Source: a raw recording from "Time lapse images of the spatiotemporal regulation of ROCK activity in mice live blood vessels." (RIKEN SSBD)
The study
Subcutaneous arterioles of living mice were imaged by two-photon microscopy before and after focal laser ablation. Across the collection, mice carried a FRET biosensor for ROCK, ERK or PKA, or a calcium sensor in smooth muscle; some received fasudil, hexamethonium, atropine or PBS.

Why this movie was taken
It is one recording from the control group, filed alongside hexamethonium and atropine recordings, apparently for comparison. Grey is the sum of two near-identical emission channels, probably a widely expressed FRET biosensor (label not recorded). It shows structure, not enzyme activity, and is not specific to smooth muscle. Single panel, one optical plane, 179 x 89 µm, 0.349 µm/pixel; 141 frames, 1.13 s apart, 0 to 158 s. Frames 1-25 are baseline; 26-41 are black, with no images. Ablation is inferred to fall in this pause, at an unrecorded moment; imaging resumes at frame 42 (46 s). The saved target, presumably the ablation site, is 50% across and 35% down. Each frame averages two raw frames, smoothed; about 9% of raw pixels are saturated. Motion and focus are uncorrected, so shifts can mimic structural change. Oblique streaks in the lumen are probably moving blood cells.

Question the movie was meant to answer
Does the arteriole's structure or calibre differ after ablation from baseline, and if so, where and when?

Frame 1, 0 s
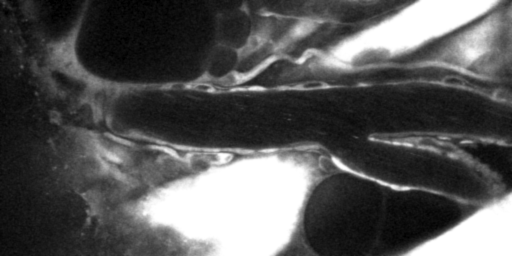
The system is a branching subcutaneous arteriole, whose calibre sets blood flow to the tissue. Endothelial cells line the lumen and smooth muscle wraps around them. In arterioles generally, muscle tone balances blood pressure: calcium activates myosin light-chain kinase, while ROCK restrains myosin phosphatase and so sustains contraction. Focal injury can provoke spasm, which limits bleeding, and autonomic nerves may modulate it; the companion hexamethonium and atropine recordings presumably test that. Here the saved target lies on the trunk wall opposite the side branch, just short of the fork.

The arteriole is now at baseline, open and apparently intact. Its trunk lumen is about 20 µm wide near the target, and both daughter branches are open. The inner lining is smooth rather than folded, which argues against strong constriction, although one plane cannot measure tone. Fine streaks in the lumen suggest moving blood cells. Thin wall cells bulge around dark ovals, probably nuclei with little sensor, but the signal does not separate endothelium from muscle everywhere. Large dark rounded cells outside are probably adipocytes, whose lipid excludes the sensor; the saturated bodies may be skeletal muscle fibres. Neither wall shows a visible gap or local narrowing, so this is the reference for any later response.

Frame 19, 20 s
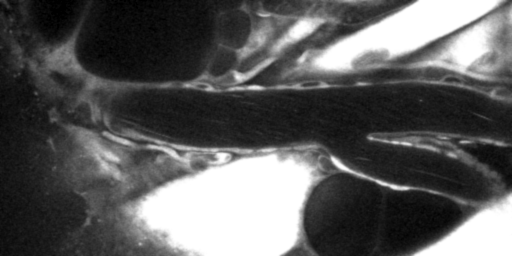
The arteriole holds a steady calibre through these 20 s of baseline, with no sign of spasm or rhythmic vasomotion. Its trunk lumen stays about 20 µm wide near the target, the fork keeps its shape, and the wall cells with dark nuclear ovals stay in place along an unbroken lining. Smooth muscle tone and blood pressure are therefore probably near balance, though calibre alone cannot show how much ROCK or calcium contributes.

Blood is probably still flowing: short streaks change from frame to frame in the trunk and both daughter branches, as expected if cells cross the scan, but they do not reveal speed or direction.

The wavy fibre beside the trunk, perhaps a nerve or connective tissue strand, disappears and returns as the tissue shifts through the focal plane. A hazy spot in the main daughter branch at 10 and 17 s accompanies such shifts, so it is more likely wall grazed by the plane than a clot.

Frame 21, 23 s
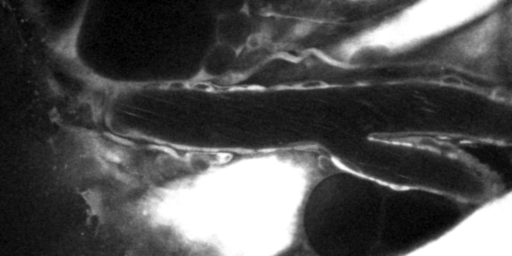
The arteriole keeps its calibre as the baseline nears its end, so smooth muscle tone and blood pressure probably remain in balance. The trunk lumen is still about 20 µm wide near the target, the wall between the daughter branches holds its shape, and the lining stays smooth. Blood is probably still flowing: a cluster of short streaks appears in the main daughter branch at 23 s, where only a faint one lay a second earlier, as expected of cells passing the scan.

The tissue outside shifts more visibly than the vessel. The wavy fibre returns while the saturated body beside it shrinks and dims at its edge. Breathing or muscle movement probably carries them through the focal plane, since a real contraction or sensor loss would not explain both changes so simply. The dark oval at that body's margin resembles a peripheral nucleus, which modestly supports a skeletal muscle fibre.

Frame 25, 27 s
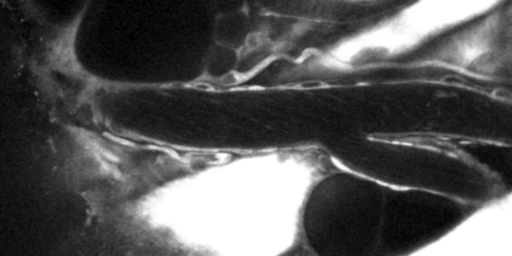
The arteriole reaches the end of its baseline still open and relaxed enough to keep its lining smooth. The trunk lumen remains about 20 µm wide near the target, both daughter branches stay open, and neither wall pinches or breaks. Smooth muscle has therefore produced no visible constriction before the recording pauses, and this is the reference for judging calibre afterwards.

Blood cells probably continue to pass. Streaks come and go in the trunk, while at 26 s the main daughter branch and fork carry shorter, curved marks, changed again by 27 s. Cells there may move at a different speed or angle relative to the scan, but these marks cannot measure flow.

Where the trunk leaves the plane, its rounded end wall fades and the lumen reaches slightly further, while cells just outside the lining brighten. The neighbouring saturated body, probably muscle, changes outline at the same time, so the tissue is more likely shifting through focus than the vessel dilating.

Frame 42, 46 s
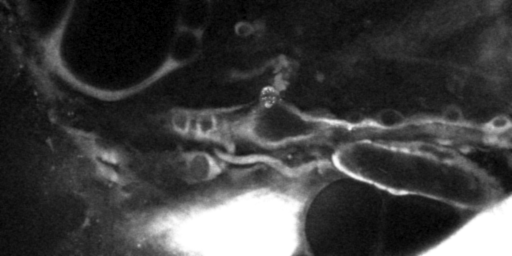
The arteriole has been injured and its lumen drastically reduced, most likely by strong smooth muscle constriction. The 20 µm trunk channel is replaced by a pocket about 20 µm long and 10 µm wide beside the target, and the main daughter branch is reduced to a thin slit. The other daughter keeps much of its width, but its mouth at the fork looks sealed by a rounded wall. Rounded wall cells with dark nuclei now bulge beside the slit, as expected when muscle shortens.

A speckled body at the target, with hazy material outside it, probably marks ablated tissue, though platelets could contribute. Injury may raise muscle calcium, with ROCK helping to hold the contraction; pressure lost through a leak could add collapse.

The adipocytes below stay in place, arguing against a whole-field shift. Muscle above has vanished, however, so displacement or focus may exaggerate the trunk's closure. The pause hides the onset.

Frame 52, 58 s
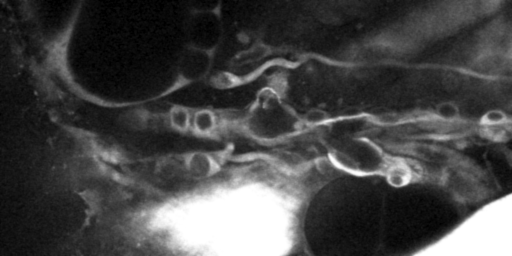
The second daughter branch, which had stayed open, now loses most of its lumen abruptly. Its sealed channel is nearly 60 µm long until 52 s; by 54 s only a pocket about 20 µm long remains near the fork, with a rounded nucleated cell at its new end and folded wall beyond. Tissue shifts through focus throughout, but the pocket stays short at 58 s when neighbouring muscle and wall cells again look much as they did at 52 s, so a real closure is more likely than a focus artefact.

The seal at the fork gives way at the same time: a dark space appears beside the pocket from 54 s and is joined to it by about 56-58 s. Trapped blood may therefore have drained into the fork as pressure fell, letting muscle tension close the branch, which is known to happen once that tension exceeds the pressure inside (PMC12941644). The order of events fits this, but the frames cannot show where the blood went.

The trunk pocket persists through the focus swings, strengthening the case for real closure. At the target, a thin domed rim encloses granules continuous with that pocket. Another control recording shows a similar rim at its target as soon as imaging resumes, so it is probably laser-altered wall; the granules may be debris or platelets, which have been imaged in mice with comparable FRET sensors (PMC7383902).

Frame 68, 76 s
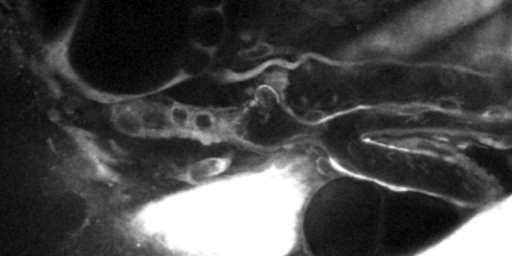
The second daughter branch reopens almost as abruptly as it closed. Its short pocket at 58 s becomes a channel over 50 µm long by about 60-61 s and stays open to 76 s, reaching about 12 µm wide, with the bulging cell at its end flattened into the wall. Smooth muscle rarely relaxes that fast, so this probably reflects blood re-entering and pushing closed walls apart, which makes loss of pressure a better explanation than fresh spasm for the earlier closure. Its source, trunk or collateral, is not visible.

The main daughter regains a narrow lumen joined to the fork from about 64 s. Granular clumps then appear inside the vessel repeatedly: at the fork and main daughter's mouth at 64 s, at the fork and into the second daughter at 69-70 s, and as loose curls at 76 s. They change within a second, while streaks show in the pocket and second daughter at 72 s, so blood is probably moving slowly and irregularly, carrying platelet aggregates or wall debris.

The trunk does not recover alike: a waist still separates its pocket from the fork, and rounded nucleated cells occupy the path on the other side, consistent with sustained local constriction. The domed rim persists at the target while granules below it rearrange and at times reach into the pocket, as loosely held platelets or debris would.

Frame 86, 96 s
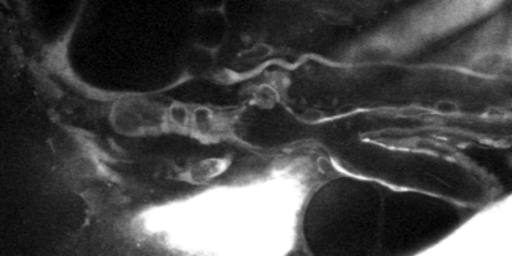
The trunk pocket regains an open path to the fork, so part of the injured segment is recovering although the vessel has not returned to baseline. The hazy waist still present at 76-79 s has cleared by 89 s, when a long streak runs from the pocket through it into the second daughter. The path is about 5-6 µm wide at 93-96 s, in planes resembling that at 76 s, which argues against a focus artefact. Returning pressure may be distending it, with some muscle relaxation possible.

The main daughter does the opposite. It narrows near the fork from about 9 µm at 82-85 s to 5-6 µm at 96 s, and a granular clump sits in its lumen from about 82 s, filling much of it at 87 s and isolated within it at 92-95 s. This is probably a lodged platelet aggregate or debris; renewed constriction or lost pressure could explain the narrowing.

Beyond the pocket, rounded nucleated cells still fill the trunk path, consistent with sustained constriction, but a hollow opens on their far side and is clear by 86 s, so closure is confined to a short segment.

At the target, the rim, loosely filled at 76 s, holds a rounded body by about 89-96 s, and the granular patch outside it has broadened. Platelets capping the wound from outside, as in punctured mouse veins (PMC8445961), would explain both; swollen damaged cells remain possible.

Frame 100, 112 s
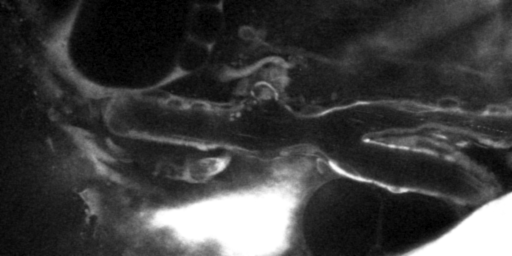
Blood flow returns through the whole injured segment, first in the main daughter and then in the trunk. The clump in the main daughter slides away from the fork between 96 and 99 s, by roughly 10 µm, and the branch behind it widens from about 5-6 to 11 µm; streaks run past by 102 s. This looks like a lodged aggregate being pushed downstream by returning pressure.

In the trunk, rounded nucleated cells still fill the path at 98 s. By 102-103 s a hazy channel separates the walls and a dashed track crosses it, so cells are already passing, but haze still blocks its end near the target until 106 s. At 107 s the trunk opens to about 11 µm within about a second, its two nuclei press into the wall, and the adipocyte outside recoils; at 108 s long streaks cross from trunk to fork. Views with similar surroundings show it closed at 98 s and open at 112 s, so focus alone is unlikely.

Muscle rarely relaxes this fast, so returning pressure probably forced apart walls held shut by reduced tension, or cleared a weak obstruction. Recovery is incomplete: at 112 s the waist is about 9 µm and the trunk about 10-11 µm, consistent with remaining tone.

The domed rim and its contents persist, and granules stay attached beside it, as expected of a plug or damaged wall that is probably limiting leakage.

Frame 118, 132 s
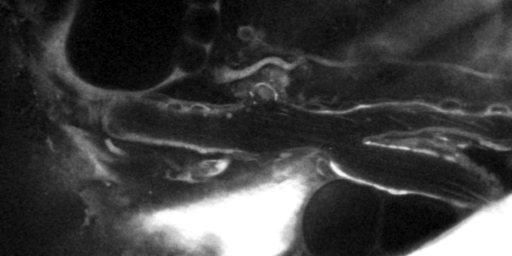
The arteriole keeps regaining calibre at its waist, now gradually rather than in sudden openings. The waist before the fork widens from about 9 µm at 112 s to roughly 12 µm by 132 s as its inward kink straightens. The trunk beyond the target gains nothing measurable and stays near 10-11 µm, although its two wall nuclei lie flat. Views at 112 and 132 s share similar surroundings, so focus alone is unlikely. Pressure probably stretches the waist as its smooth muscle slowly gives up force, while muscle beyond the target holds its new length; stiffened or swollen wall could also hold it there, well below the 20 µm baseline.

Streaks pass the target and enter both daughters at 132 s, supporting resumed blood movement. Several granules on the lumen edge beside the target dwindle to one or two, perhaps carried off by flow or moved out of plane. The main daughter blurs at 125-129 s as focus shifts, but distinct granules about 2-3 µm across lie within its lumen at 128-129 s and are fading by 131 s. They are probably small platelet aggregates or debris passing or briefly lodging, without closing the branch.

The domed rim still encloses its rounded body without visibly growing into the lumen, so the probable plug or damaged wall seems stable under the restored flow.

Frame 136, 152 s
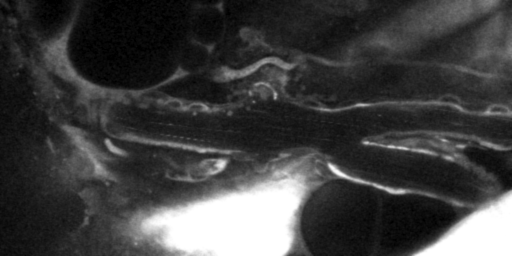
The arteriole's recovery slows. The waist before the fork gains only about 1.5 µm, reaching roughly 13.5 µm as its wall straightens, while the trunk beyond the target stays near 11 µm, below its 20 µm baseline. With the lumen continuous again, pressure and remaining muscle tone are probably approaching a new balance; swelling or stiffening of the injured wall could also hold it narrower. Haze in the trunk at 135-149 s comes and goes with focus, so it does not show renewed spasm.

The main daughter carries another clump. A rounded granular body sits in its lumen at 144-146 s, then granular material shifts more than 10 µm away from the fork and the larger piece is gone by 151 s, leaving a small one. It moves along the branch while the walls stay put, so it is probably a platelet aggregate or debris lodging and then washing downstream, not grazed wall.

Blood probably runs through the whole trunk: at 152 s a row of evenly spaced dashes follows the wall opposite the target, as expected when one bright body is caught on successive scan lines. It may be a platelet or leukocyte, since red cells probably carry little sensor.

Two granules about 2 µm wide sit on the target-side wall at 146 and 152 s despite this movement, so they are probably adherent platelets or cell blebs. The domed rim persists without extending lastingly into the lumen, consistent with a stable seal.

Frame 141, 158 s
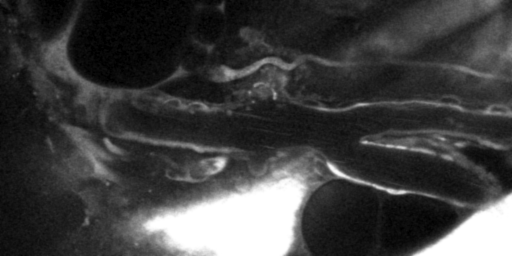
The arteriole ends the recording open but narrower than at baseline, with no new constriction or dilation. Its waist stays near 13.5 µm and the trunk beyond the target near 11 µm, against 18-20 µm before the pause, so pressure and remaining muscle tone are probably close to balance, though wall swelling could contribute. Within this record the lumen is continuous again in under two minutes, but regains only roughly 60-75% of its diameter there.

Blood probably still crosses the injured segment: fresh streaks lie near the fork at 153 s and beside the target at 158 s. They are sparse at 155-156 s, when tissue shifts through focus, so that does not show that flow stopped. A small granular cluster in the main daughter at 155-157 s is largest at 156 s and only traces remain by 158 s. It lies clear of both walls, so it is more likely a small aggregate or debris than grazed wall.

The two wall granules and the domed rim stay in place, which supports adhesion and a stable seal, but this plane cannot exclude leakage elsewhere. A U-shaped fold opposite the target comes and goes with focus, so it is not a new bulge.

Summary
A branching subcutaneous arteriole sets local blood flow by balancing smooth muscle tension against blood pressure; elsewhere, muscle calcium and ROCK are known to sustain that tension (PMC8339585). From 0 to 27 s this arteriole keeps a steady trunk lumen of about 20 µm, and cell-like streaks suggest flow. Imaging then pauses. At 46 s the trunk is reduced to a pocket beside the target, the main daughter to a slit, and wall cells bulge inward, most likely through spasm combined with pressure loss.

The second daughter closes between 52 and 54 s, as its seal at the fork gives way, and reopens between 58 and 61 s. Granular clumps, probably platelet aggregates or debris, then appear in the fork and daughters. The waist before the fork is open by 89 s. The main daughter narrows again and holds a clump until this slides downstream at 96-99 s. The trunk beyond the target first parts at 102 s and opens to about 11 µm in about a second at 107 s, followed by streaks along its length. It widens no further, while the waist creeps to about 13.5 µm by 158 s. A domed structure, probably laser-altered wall with a plug, persists at the target.

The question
Yes: structure and calibre differ clearly from baseline. Frames at 0 and 27 s show an open vessel; those from 46 to 76 s show trunk closure, a sealed or narrow waist and a slit-like main daughter, with wall disruption at the target. Recovery shows at 89, 99, 107 and 132 s, but the trunk remains narrower at 158 s. Another control recording also narrows, closes and reopens within tens of seconds, so this course is not unique to one vessel.

The movie answers the question only partly. The black frames hide the onset and the ablation itself, and one moving plane can exaggerate closure, although recurring surroundings support the main changes. It cannot separate spasm from pressure loss, or test nervous control alone.

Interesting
The second daughter closes and reopens within seconds. Arterioles are known to shut when smooth muscle tension exceeds the pressure inside (PMC12941644), so a pressure drop could close a toned branch without fresh contraction, and refilling would reopen it. I am moderately confident; faster volumetric imaging with labelled plasma, alongside muscle calcium, would separate the two.

The daughters recover unequally. By 158 s the second regains roughly its baseline width of 13 µm, but the main daughter stays near 8 µm along most of its length against about 17 µm, and clumps repeatedly lodge there and move on. Constriction may have spread along one branch, factors released by trapped platelets may sustain it, or leaked fluid may compress it. The narrowing is fairly secure, its cause is not; calcium imaging in both branches, platelet labels and a plasma tracer would test this.

The domed rim, about 9 µm across, is clear at the target by 52 s and gains a rounded body by about 89-96 s while the granular patch outside broadens, without blocking the lumen. A similar rim in another control from its first frame after ablation favours laser-altered wall over a growing bleb. The filling and outer patch could be platelets capping the wound from outside, as in vein punctures (PMC8445961). My confidence is moderate for the rim and low for the filling; platelet and endothelial labels, or platelet depletion, would decide.

